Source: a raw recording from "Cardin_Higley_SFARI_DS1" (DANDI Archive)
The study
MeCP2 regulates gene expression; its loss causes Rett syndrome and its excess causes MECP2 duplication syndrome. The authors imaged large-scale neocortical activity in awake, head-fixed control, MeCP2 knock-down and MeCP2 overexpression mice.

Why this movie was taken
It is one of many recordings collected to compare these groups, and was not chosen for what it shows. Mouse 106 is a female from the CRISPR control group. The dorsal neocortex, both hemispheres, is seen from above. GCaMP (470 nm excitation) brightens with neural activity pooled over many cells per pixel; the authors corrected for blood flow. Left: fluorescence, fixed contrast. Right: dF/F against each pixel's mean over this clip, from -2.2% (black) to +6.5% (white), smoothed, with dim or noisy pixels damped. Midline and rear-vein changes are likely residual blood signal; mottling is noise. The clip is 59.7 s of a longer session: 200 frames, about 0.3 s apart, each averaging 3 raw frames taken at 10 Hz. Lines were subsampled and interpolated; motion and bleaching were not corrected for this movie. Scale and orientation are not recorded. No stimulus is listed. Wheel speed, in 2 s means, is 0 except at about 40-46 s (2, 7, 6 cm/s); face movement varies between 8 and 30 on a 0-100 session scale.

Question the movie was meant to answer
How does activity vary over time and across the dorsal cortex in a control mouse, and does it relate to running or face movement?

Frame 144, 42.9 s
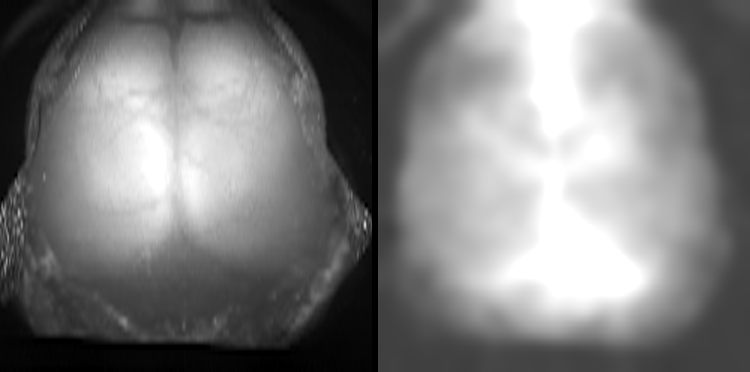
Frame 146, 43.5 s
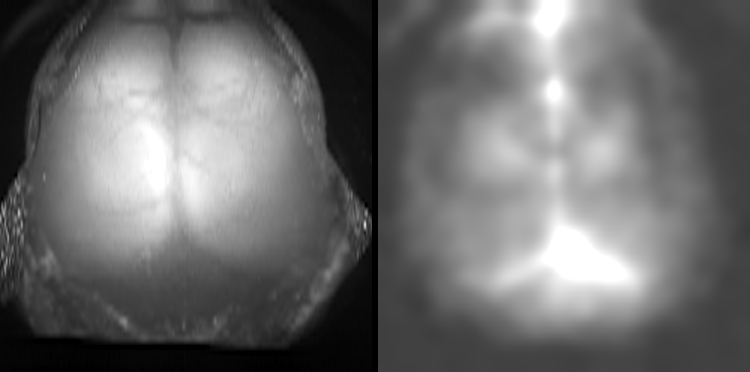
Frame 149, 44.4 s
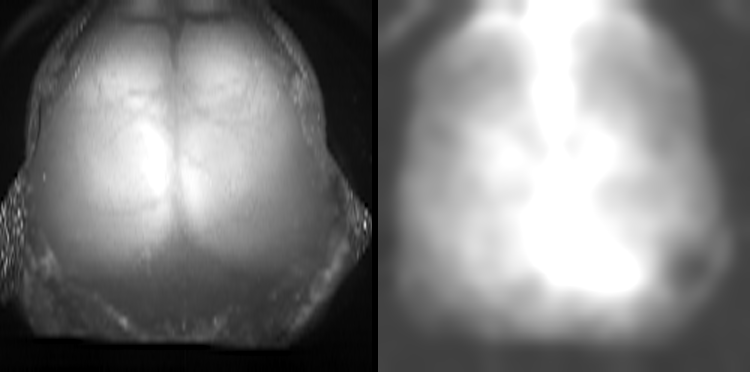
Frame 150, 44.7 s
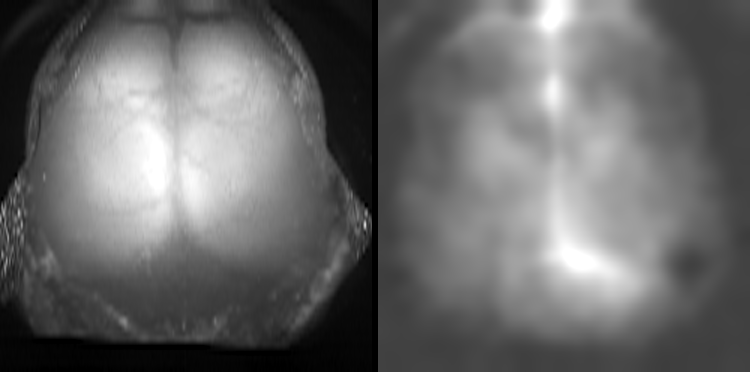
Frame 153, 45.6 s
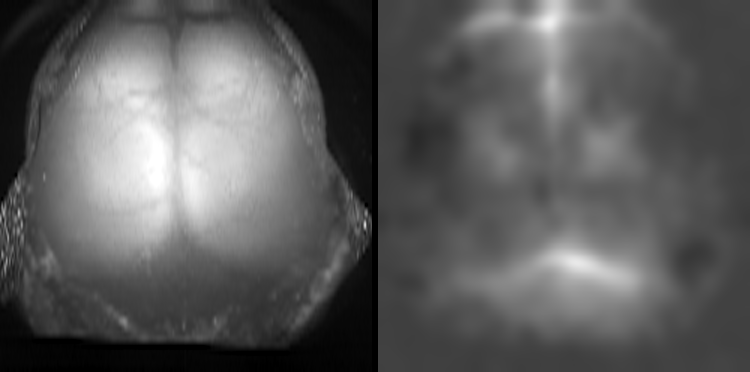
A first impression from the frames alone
Matched medial areas stand out only during the one running bout and fade over about a second. The frames show two matched areas distinct from 41.1 s, clearest at 43.5-44.1 s and still visible at 45.6-45.9 s, while the broad cortical signal rises and falls around them. At 45.6 s the midline between them is no brighter than they are, so sinus spillover is unlikely. They do not clearly reappear at rest. Established: hindlimb and trunk cortex receives stepping feedback. Inference: this is a local stepping-linked sensory and motor signal on top of broad arousal. Weakness: one bout, and local blood volume could also be patterned there.

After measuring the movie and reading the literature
Paired brain patches brighten as mouse runs
During its one short run, this mouse showed two matching patches of cortex, one on each side and probably the limb areas, that brightened more than their surroundings and faded within a few seconds; one of the four other running clips showed a clear pair too, and whether the cause is nerve activity or blood could not be tested.

What cannot be tested comes first. There is no calcium-independent channel, atlas, touch map or limb video here, so whether the patches are neural, and whether they are limb cortex, is inference.

What is seen is clear. The clip holds one run, at about 40-46 s. During it two matched patches beside the midline rose above their own surround from -0.19 +/- 0.19 % at rest to 2.08 % at 43.8 s, and were gone by 47.4 s. The fade takes about 3.5 s from the peak; "about a second" holds only from the end of the last moving wheel bin.

They are not a brighter copy of the global signal: frames of similar surround brightness before the run lacked the excess, and regressing out the midline left it. Other symmetric positions showed nothing comparable. Estimated in-plane motion was at most 0.02 px.

Could the processing have made them? Right-panel smoothing and damping did not, since the left panel shows the same course. Line subsampling, interpolation and three-frame averaging blur edges and timing but would not create a symmetric pair in this one period. The clip mean as baseline shifts all values and mutes the signal in a clip that is nearly all running. Clipping hid part of the peak: 43 % of patch pixels were white in the peak frame. Errors in blood correction could produce a patterned signal and remain open.

Repetition is limited. Of four other running clips, one (mouse 424) shows a clear pair, two show weak or one-sided forms and one none. In mouse 424, strong face movement with a still wheel left the contrast at -0.15, against 0.29 while running and -0.20 in quiet. With global and midline signals held constant, contrast-wheel correlation was 0.51 in the main clip but only 0.34, 0.31, -0.38 and 0.15 in the others. That counts against a general, patch-specific link to speed. Nothing is claimed about MeCP2 groups.

Two further results cut against "only during running": small excursions with the wheel at 0 at 34.5 s (z 3.5) and 49.5-50.1 s (z up to 4.5).

The best reading, about 70 %, is limb sensorimotor activation with running. The main rival, about 20 %, is blood: limb-area arteries dilate selectively in running mice (PMC7556878).

The biology is in print. The nearest paper opened, PMC5883328, found limb sensorimotor cortex the only one of five areas significantly positively correlated with running, in 17 mice; PMC10120783 found somatosensory nodes most active in steady walk with calcium imaging. No source paper was found. What remains is a good single example of a known effect.

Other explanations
1. Locally patterned blood volume, or over-correction for it: about 20 %. For: arteries in limb cortex dilate selectively during running (PMC7556878), midline and rear veins change strongly in the same frames, and whether and how this file was corrected cannot be checked here. Against: contrast rises within about 1 s, and more blood should darken 470 nm fluorescence (established optics), so brightening needs over-correction. Midline regression leaves the excess, but a midline trace is not a model of local tissue blood. Not excluded.
2. Constant local gain on a global signal: about 2 %; rejected in the main clip by matched-surround frames.
3. Sinus spillover: about 2 %. Patches are separate from the midline; at 45.3-45.9 s midline was 1.18, 1.30, 0.74 against patches 1.2-2.6.
4. Brain motion or focus change: about 3 %. In-plane motion is absent; axial motion is not measurable here.
5. Other body movement or arousal without stepping: about 3 % as sole source. Face-only bins in mouse 424 lack the contrast. But in the main clip a small rise (z 3.5) at 34.5 s coincides with high face movement (30) and a still wheel, and there is another at 49.5-50.1 s. Unseen limb or postural movement would fit both.

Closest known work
Nearest: PMC5883328 (opened in passages). Widefield voltage imaging; limb sensorimotor cortex (Mlimb) was the only one of five areas with significantly positive correlation with running (n = 17 mice), barrel cortex significantly negative. Same: limb-area increase with running. Differs: voltage indicator, left hemisphere window, many sessions. Captions of Fig 1H-J say they map this; not viewed.
PMC10120783 (opened in passages). Widefield GCaMP6f with 405 nm correction: widespread increase at start, then S1 nodes most active in steady walk. Same: calcium, broad plus somatosensory component. Differs: independent-component nodes, group averages. Fig 2A,C captions relevant, not viewed.
PMC7556878 (opened in passages). Neural activity and arterial dilation both rise in forelimb/hindlimb S1 during locomotion. Same locus; supports the blood rival too. Differs: electrodes and vessels.
PMC11931294 (not opened; title and summary only): running lowers haemodynamic signal in large veins.
Left as new: nothing established; only an individual bout's time course in this dataset.

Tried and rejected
Constant-gain model (rejected in main clip); midline spillover; in-plane motion; right-panel smoothing or damping (left panel agrees); same metric elsewhere (null in main). Face movement rejected as sole source in mouse 424, not fully in the main clip. Specificity across clips: the better patch position ranked 1 or 2 of 20 for wheel correlation in main, other2, other3 and other5 and 3 in other4; other6 also ranked 1 on a single bin, so rank alone is weak. Partial correlations for other2-5 were modest or negative, so wheel correlation alone was not counted as repetition. Wheel lag not resolvable from 2 s means.

